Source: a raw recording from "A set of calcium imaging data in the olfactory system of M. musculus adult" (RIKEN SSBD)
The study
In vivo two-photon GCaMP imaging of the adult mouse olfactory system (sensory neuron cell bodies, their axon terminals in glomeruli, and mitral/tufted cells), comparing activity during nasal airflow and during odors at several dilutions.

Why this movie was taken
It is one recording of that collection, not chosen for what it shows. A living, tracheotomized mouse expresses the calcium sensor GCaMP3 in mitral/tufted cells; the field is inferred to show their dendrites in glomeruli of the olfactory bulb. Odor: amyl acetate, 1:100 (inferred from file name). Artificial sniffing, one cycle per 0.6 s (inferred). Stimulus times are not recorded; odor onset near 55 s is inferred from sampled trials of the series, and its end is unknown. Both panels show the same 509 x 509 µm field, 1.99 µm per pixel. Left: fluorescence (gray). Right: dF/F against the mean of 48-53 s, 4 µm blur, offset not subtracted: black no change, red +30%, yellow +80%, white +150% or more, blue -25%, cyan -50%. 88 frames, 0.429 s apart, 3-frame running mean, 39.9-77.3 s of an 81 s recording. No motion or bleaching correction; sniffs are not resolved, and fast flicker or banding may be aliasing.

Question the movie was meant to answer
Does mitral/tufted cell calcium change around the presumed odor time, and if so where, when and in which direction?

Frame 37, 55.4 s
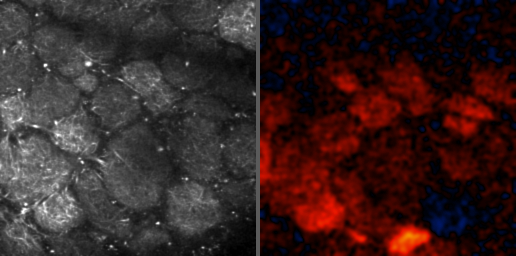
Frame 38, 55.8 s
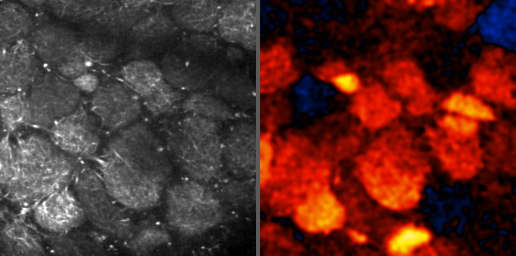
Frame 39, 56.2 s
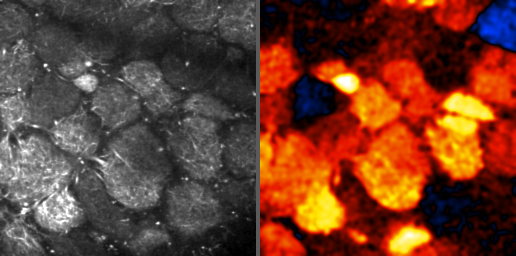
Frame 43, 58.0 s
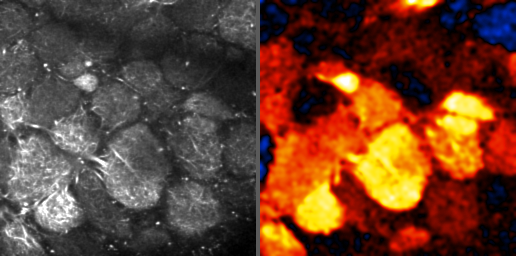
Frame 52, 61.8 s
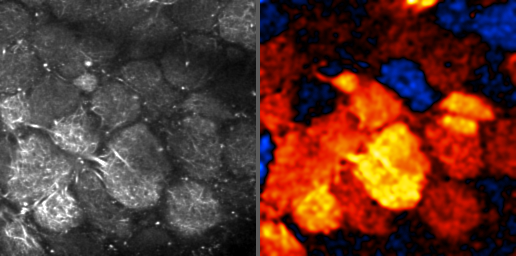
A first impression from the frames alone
One glomerulus is active at both transitions and near baseline between them. Seen: it reaches about +115% at 56.2 s, falls to roughly +30% by 58.0 s, stays near baseline from about 60 s, rises again from 69.1 s to about +60% at 71.7 s, then fades. The second rise starts more than a second after the lower-field drop at 67.4 s and builds over several sniffs, unlike the abrupt first rise. The isolated glomerulus on similar rows stays near baseline during the second rise, arguing against focus change. Inference: strong early drive may be cancelled by delayed inhibition or receptor block and then released as odor clears. A receptor passing twice through an optimal concentration, once as odor arrives and once as it washes out, would also give this.

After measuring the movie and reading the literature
Glomerulus fires at odor start and odor end
In a mouse smelling amyl acetate, one cluster of olfactory-bulb output dendrites lights up as the presumed odor begins, falls silent within about four to five seconds while many neighbours stay active, and lights up again more slowly around the presumed odor end, in all three recordings of that field; the cause was not tested.

What cannot be tested comes first: there is no blank-air trial, no second odor duration or dilution, no sensory-terminal imaging and no stimulus log. The cause of what follows is therefore open.

What is seen is solid. Many glomeruli in this field stay bright through the presumed amyl acetate pulse; others dim, or brighten only at its end. The glomerulus cut by the lower edge brightens by 140-157%, returns to baseline in four to five seconds, stays there for about eight, and brightens again by 64-70% around the time the sustained glomeruli switch off. This occurs in 3 of 3 recordings. The second rise is slower, 2.6-3.3 s against 1.0 s. One more region, of 19 hand-placed ones, does the same in 3 of 3 with smaller amplitude and a clear dip between; a third does so in 1 of 3. All are from one field, one odor and one dilution.

Artefact is unlikely. Drift is at most 0.3 pixel, nothing is clipped at zero or duplicated, the parts of the glomerulus agree, an isolated glomerulus at nearby rows is quiet during the second rise, and both peaks survive background subtraction. The three-frame mean blurs timing but cannot create two peaks 15 s apart.

Several details did not hold. The second rise begins at about 68.2 s, close to the half-fall of the sustained glomeruli, not over a second later. 'First to respond' may reflect scan order. The first peak moves with onset from trial to trial, but the second does not move consistently, so its link to odor end is by timing in three trials only.

On mechanism, I first leaned to a sensory input that works only in a band of concentration, because the glomerulus seemed hardly suppressed. That argument failed: its baseline is barely brighter than dark tissue, and with this removed the middle phase is 39-60% below baseline, though such values are unstable. Residual odor also failed a simple latency test. Inhibition followed by release is now slightly favoured (45% against 40%). Against it, top-field regions brighten at the end without having been suppressed, and a region at the right has the same early shutdown but no second peak.

Offset responses, suppression and rebound in mouse bulb glomeruli are known. The nearest paper opened, PMC13066794, describes nearly exclusive ON and OFF glomeruli. What is left as new is a repeatable glomerulus belonging to both and silent between, which may also be plotted in the unavailable source paper. I score it as a new case of a known kind.

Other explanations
1. Peripheral concentration window: sensory input blocked or saturated at high concentration and active again as odor washes out (about 40%). For: drive seems to end within about 2 s of onset (deconvolution with assumed decay times); slow graded second peak; other ROIs stay active after the drop (LL off +0.54 to +0.65). Against: early onset does not predict persistence after the drop (12 ROIs, Spearman -0.07, p 0.83; 176 blocks, rho 0.00), and the dim-baseline correction removes my earlier argument that suppression is absent.
2. Adaptation plus a separate off process, such as a change of air flow or a valve contaminant (about 10%). For: no stimulus log; several ROIs rise only at offset. Against: slow, graded second rise.
3. Two overlapping structures or out-of-focus light (about 4%). Against: left, centre and right thirds show similar off/on ratios, 0.46-0.55 in all three recordings.
4. Motion, focus or processing artefact (about 1%). Against: drift <=0.3 px, no clipping at zero, no duplicate frames, and the isolated glomerulus at nearby rows is near 0 during the second rise.

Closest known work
Nearest: PMC13066794 (opened, passages read): mouse mitral/tufted glomerular dendrites, Thy1-GCaMP6f, awake, 5 s odors. Same: ON and OFF glomerular responses and rebound after suppression. Differs: it describes nearly mutually exclusive ON and OFF ensembles; left as new is a glomerulus belonging to both and silent between. No such example was seen in the passages read, but its figures were not examined and 'nearly' leaves room for it.
PMC3578271 (opened): OFF responses in 2% of responding glomerular regions, and OFF latency follows odor duration (isoamyl acetate). Differs: OFF alone.
PMC8059884 (opened): 3.5% of glutamate responses biphasic (excited and suppressed). Differs: no second excitation in the passages read.
PMC4219419 (opened): mitral cells occasionally show off-responses, tufted cells none in almost 1000 pairs.
PMC8578712 (opened): mitral/tufted suppression persists under GABA-B block.
PMC6397952 (opened): cells selective for concentration increments or decrements. Differs: either, not both.
PMC3610170 (opened): apparent offset responses can come from sniff bursts in awake mice.

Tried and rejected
Focus or motion, clipping, duplicated frames and two adjoining sources: tested, not supported. Neuropil spill does not create the peaks: they survive local background subtraction. 'Earliest glomeruli persist longest': no correlation. 'Both peaks shift together across trials': withdrawn for the second peak. 'Barely below baseline favours a peripheral cause': withdrawn. The lower-right region counted as on-off in three trials by pixel maxima fails in 2 of 3 by ROI mean.
Could processing have made it? The 3-frame mean smears onsets by about 0.4 s and limits the first rise time, but cannot make two peaks some 15 s apart. The baseline choice (48-53 s) sets the zero but not the shape. The excerpt ends at 77.3 s, so the final return is not seen.
No direct mouse match for high-concentration block was found in the titles and openings returned; two last searches were refused at the limit.

